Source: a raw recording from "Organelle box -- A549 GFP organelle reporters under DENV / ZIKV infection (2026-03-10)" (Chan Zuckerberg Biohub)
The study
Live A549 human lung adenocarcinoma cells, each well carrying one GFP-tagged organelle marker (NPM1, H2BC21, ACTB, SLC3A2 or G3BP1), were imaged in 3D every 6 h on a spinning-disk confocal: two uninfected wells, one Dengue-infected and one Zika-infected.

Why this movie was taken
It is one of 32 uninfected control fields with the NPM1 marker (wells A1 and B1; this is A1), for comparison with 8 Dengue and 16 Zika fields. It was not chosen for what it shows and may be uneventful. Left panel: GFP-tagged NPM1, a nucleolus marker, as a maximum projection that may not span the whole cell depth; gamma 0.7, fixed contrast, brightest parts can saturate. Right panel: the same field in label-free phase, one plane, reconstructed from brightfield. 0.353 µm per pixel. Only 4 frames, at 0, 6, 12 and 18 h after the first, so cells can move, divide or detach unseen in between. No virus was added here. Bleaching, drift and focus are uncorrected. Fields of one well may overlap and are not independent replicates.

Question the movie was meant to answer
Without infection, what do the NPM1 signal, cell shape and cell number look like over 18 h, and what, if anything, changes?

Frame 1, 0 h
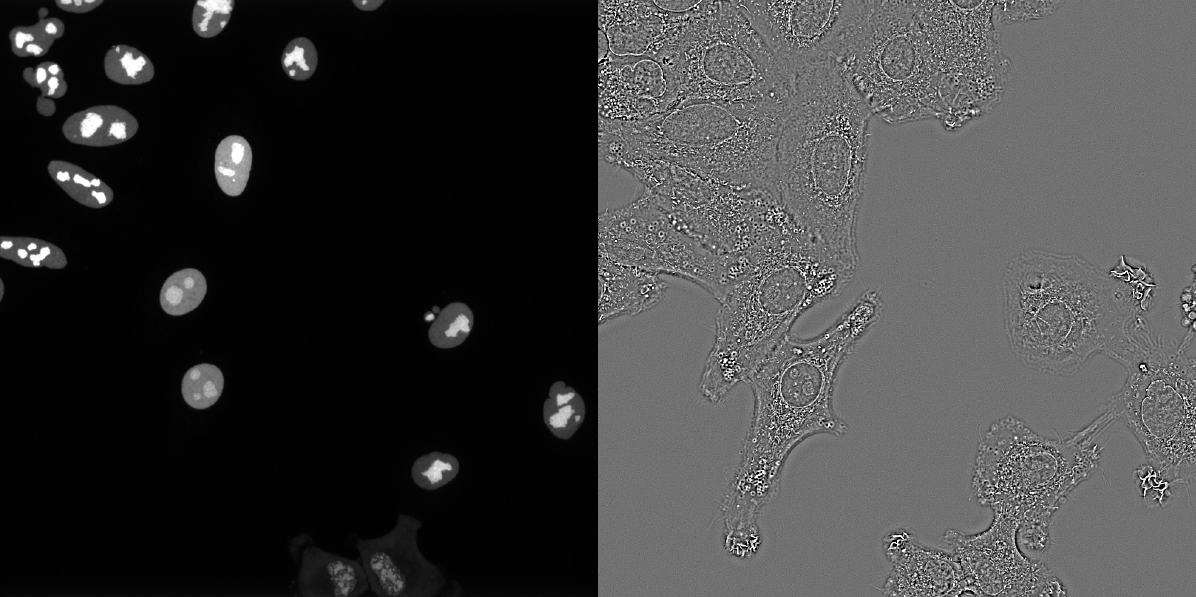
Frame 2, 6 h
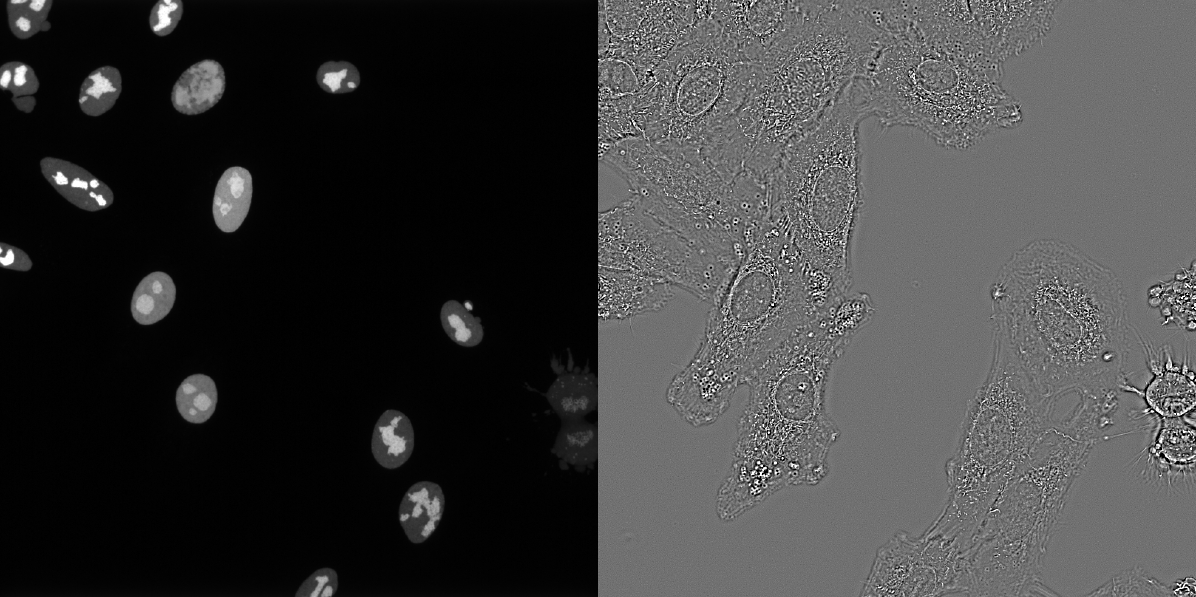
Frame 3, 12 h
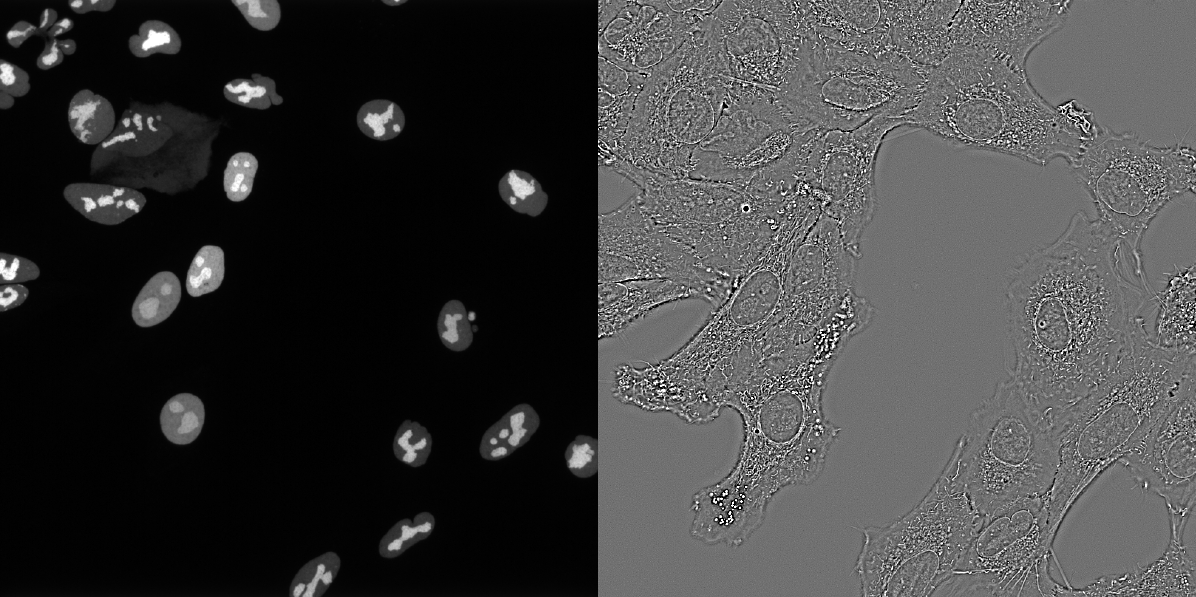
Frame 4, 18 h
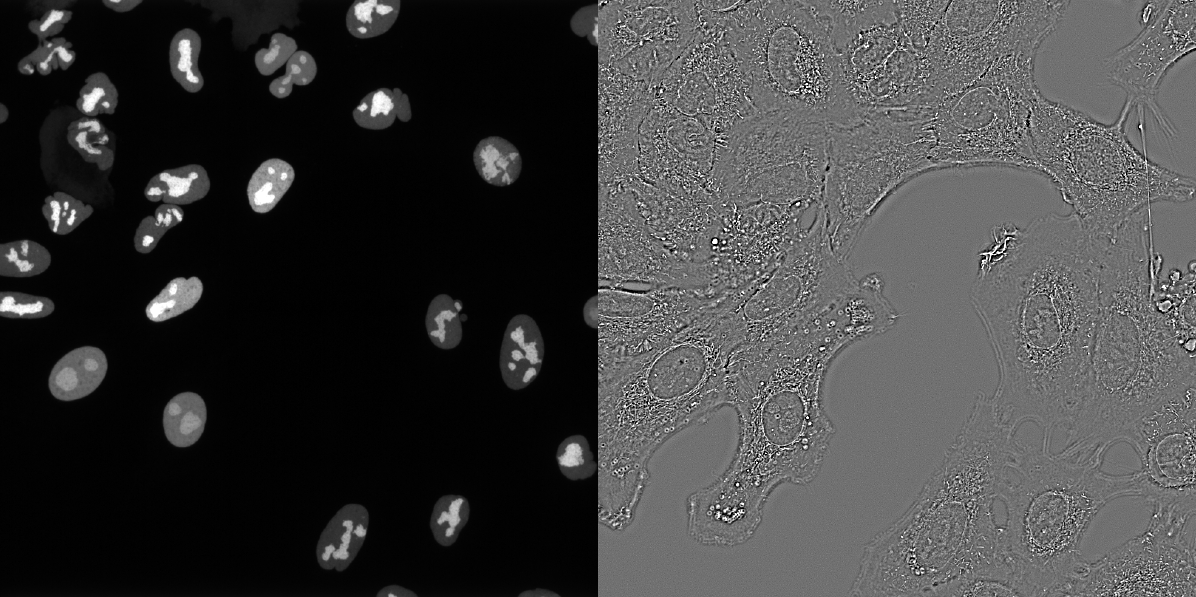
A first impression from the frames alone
A spread interphase cell has NPM1 throughout its cytoplasm yet keeps distinct nucleoli. At 12 h NPM1 fills a broad, angular cytoplasm while the large dim nucleus keeps a straight rod-like nucleolus and several smaller ones. At 18 h a cell nearby has weaker cytoplasmic NPM1 and a folded nucleus with a curved nucleolus around a dark gap. This differs from the mitotic pair, which is rounded with NPM1 in granular bands. A ruptured envelope releasing the mobile nucleoplasmic pool while nucleolar NPM1 stays bound, followed by repair and re-import, would fit. Slow import after mitosis, altered NPM1 export and a different cell at 18 h all remain open. It matters for the infection comparison because cytoplasmic NPM1 could be mistaken for a viral effect.

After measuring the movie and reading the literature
One uninfected cell with nucleolar protein in cytoplasm
In an uninfected lung cancer cell culture, one flat cell had a protein that normally stays in the nucleus spread through its whole body while its nucleoli stayed distinct, perhaps because its nuclear wall had torn, though this was not tested.

What the rupture idea needs, a barrier or rupture reporter, lamin or DNA stain, a 3D stack and dense timing, is missing here. The sequel proposed by the first reader, repair and re-import by 18 h, came out against: the 18 h cell has a smaller nucleus and less total signal. The cause is therefore untested.

What is seen is clear but is one cell. NPM1 normally sits in nucleoli with a thinner pool in the nucleoplasm. At 12 h, 1 cell has GFP through its whole flat, angular body; none of the other 25 segmented nuclei or lobes in that frame does. Its nucleus is only 1.4-2 times brighter than its cytoplasm, depending on method, yet a rod-shaped nucleolus and several small ones remain distinct. Its nucleoplasm is dimmer than all 44 reference nucleus-frames, while its total is within their range, suggesting redistribution rather than over-production. Its nucleoli have normal area but are also somewhat dimmer than four neighbours'.

Cells that seem to have just divided also carry cytoplasmic NPM1, usually with smaller nuclei and granular NPM1. The 12 h cell lacks a visible sister and has a nucleus of 277 µm². That makes ordinary mitotic exit less likely, but a sister could be outside the field, and the large nucleus also suits a failed division or late G2. My first argument, that nucleoli mature in step with re-import, does not hold cleanly: four cells with many bodies have high ratios, the 18 h cell is compact at about 5, and a granularity score does not separate the 12 h cell. Sister similarity is only partial. I have lowered rupture to about 50%.

Could processing make this? A maximum projection can lay cytoplasm above or below the nucleus over it, and a thin nucleus looks dimmer, so the exact ratio, the 41% share and the totals are uncertain; the black point behind the gamma is unknown. It cannot create a cell-shaped GFP area bounded by background, absent around neighbours at the same contrast. The 6 h sampling does hide division and repair.

No second such cell appeared in five other movies (302 interior nucleus-frames plus viewing). No rate, and no statement about infection, follows. There is no source paper. The nearest paper opened, PMC4962089, already shows spontaneous interphase rupture with a mobile reporter leaking beside a bound one. What is left is a possible NPM1 example in A549. The practical point is narrow: cytoplasmic NPM1 occurs in these uninfected wells, so alone it does not indicate infection.

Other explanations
Failed or slipped mitosis, one tetraploid early-G1 cell: about 18%. For: no sister seen, nucleus about twice the 81-161 µm² of apparently post-mitotic uninfected cells. Against: rod-like compact nucleolus at the lowest N/C measured, whereas 4 of 4 apparent just-divided cells with N/C 4-8 look finely granular by eye. This contrast is weak: the score does not separate them, and the 18 h cell is compact at about 5. 
Late G2/prophase before envelope breakdown: about 12%. For: large single nucleus, low barrier. Against: flat, no visible condensed chromosomes; no DNA stain. 
Slow import after an ordinary division: about 8% for the 12 h cell; at least as likely as rupture for the 18 h cell, whose N/C and size overlap post-mitotic cells. 
Dying or stressed cell: about 6%. For: bunched organelles, faint outline. Against: still spread, cytoplasmic GFP retained; dying cells in the Zika field are rounded. 
Altered NPM1 export or variant cell: about 5%, untestable here. 
Projection or display artefact: about 1% for the presence of cytoplasmic GFP.

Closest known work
NEAREST OPENED: PMC4962089 (passages read). Spontaneous interphase ruptures seen as an NLS reporter entering cytoplasm while bound H2B stays; unmodified HT cells ruptured infrequently (5-10%); recovery half-times from minutes to about an hour. Same: mobile pool leaks beside a bound one, unperturbed culture. Differs: not NPM1, not A549, densely timed and with a reporter. Left as new: at most one A549 cell in which NPM1 would be the leaking marker with nucleoli retained. 
PMC8928808 (passages read): A549 lamin-B thins at curved poles; rupture displaces nuclear repair factors. No NPM1. 
PMC13761373 (passages read): nuclear blebs usually precede repeated ruptures, MEF and HT1080, NLS-GFP. 
PMC8750110 (passages read): its reference list names Vargas et al. 2012 on transient rupture in human cancer cells, which I could not open. 
Abstracts only: PMC11123513, PMC5133708 (NPM1 to nucleoplasm under stress).

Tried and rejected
Linking 12 h to 18 h: not supported. Tracing the 12 h cell back to 6 h: inconclusive. 
Nucleolar maturation as a clock after mitosis: rejected as a clean test. Cells with many bodies also occur at N/C 11-29 (4 cells in B1 field 3 at 12 h), the 18 h cell is compact at about 5, and the granularity score does not separate the 12 h cell. 
Sister similarity: not a firm test. Two cells per pair match at 0 h (4.2, 4.2) and in B1 field 3 at 18 h (9.6, 11.1), loosely in B1 field 9 (5.9, 8.3); other apparent pairs differ (24 and 11; 29 and 16) and pairing is inferred. I withdraw the Zika pair's 26/28: it rested on 1 and 411 cytoplasm pixels and boxes give 61 and 41. 
First mask of the 12 h cell merged with its neighbour; one neighbour box missed. A sixth movie could not be opened.

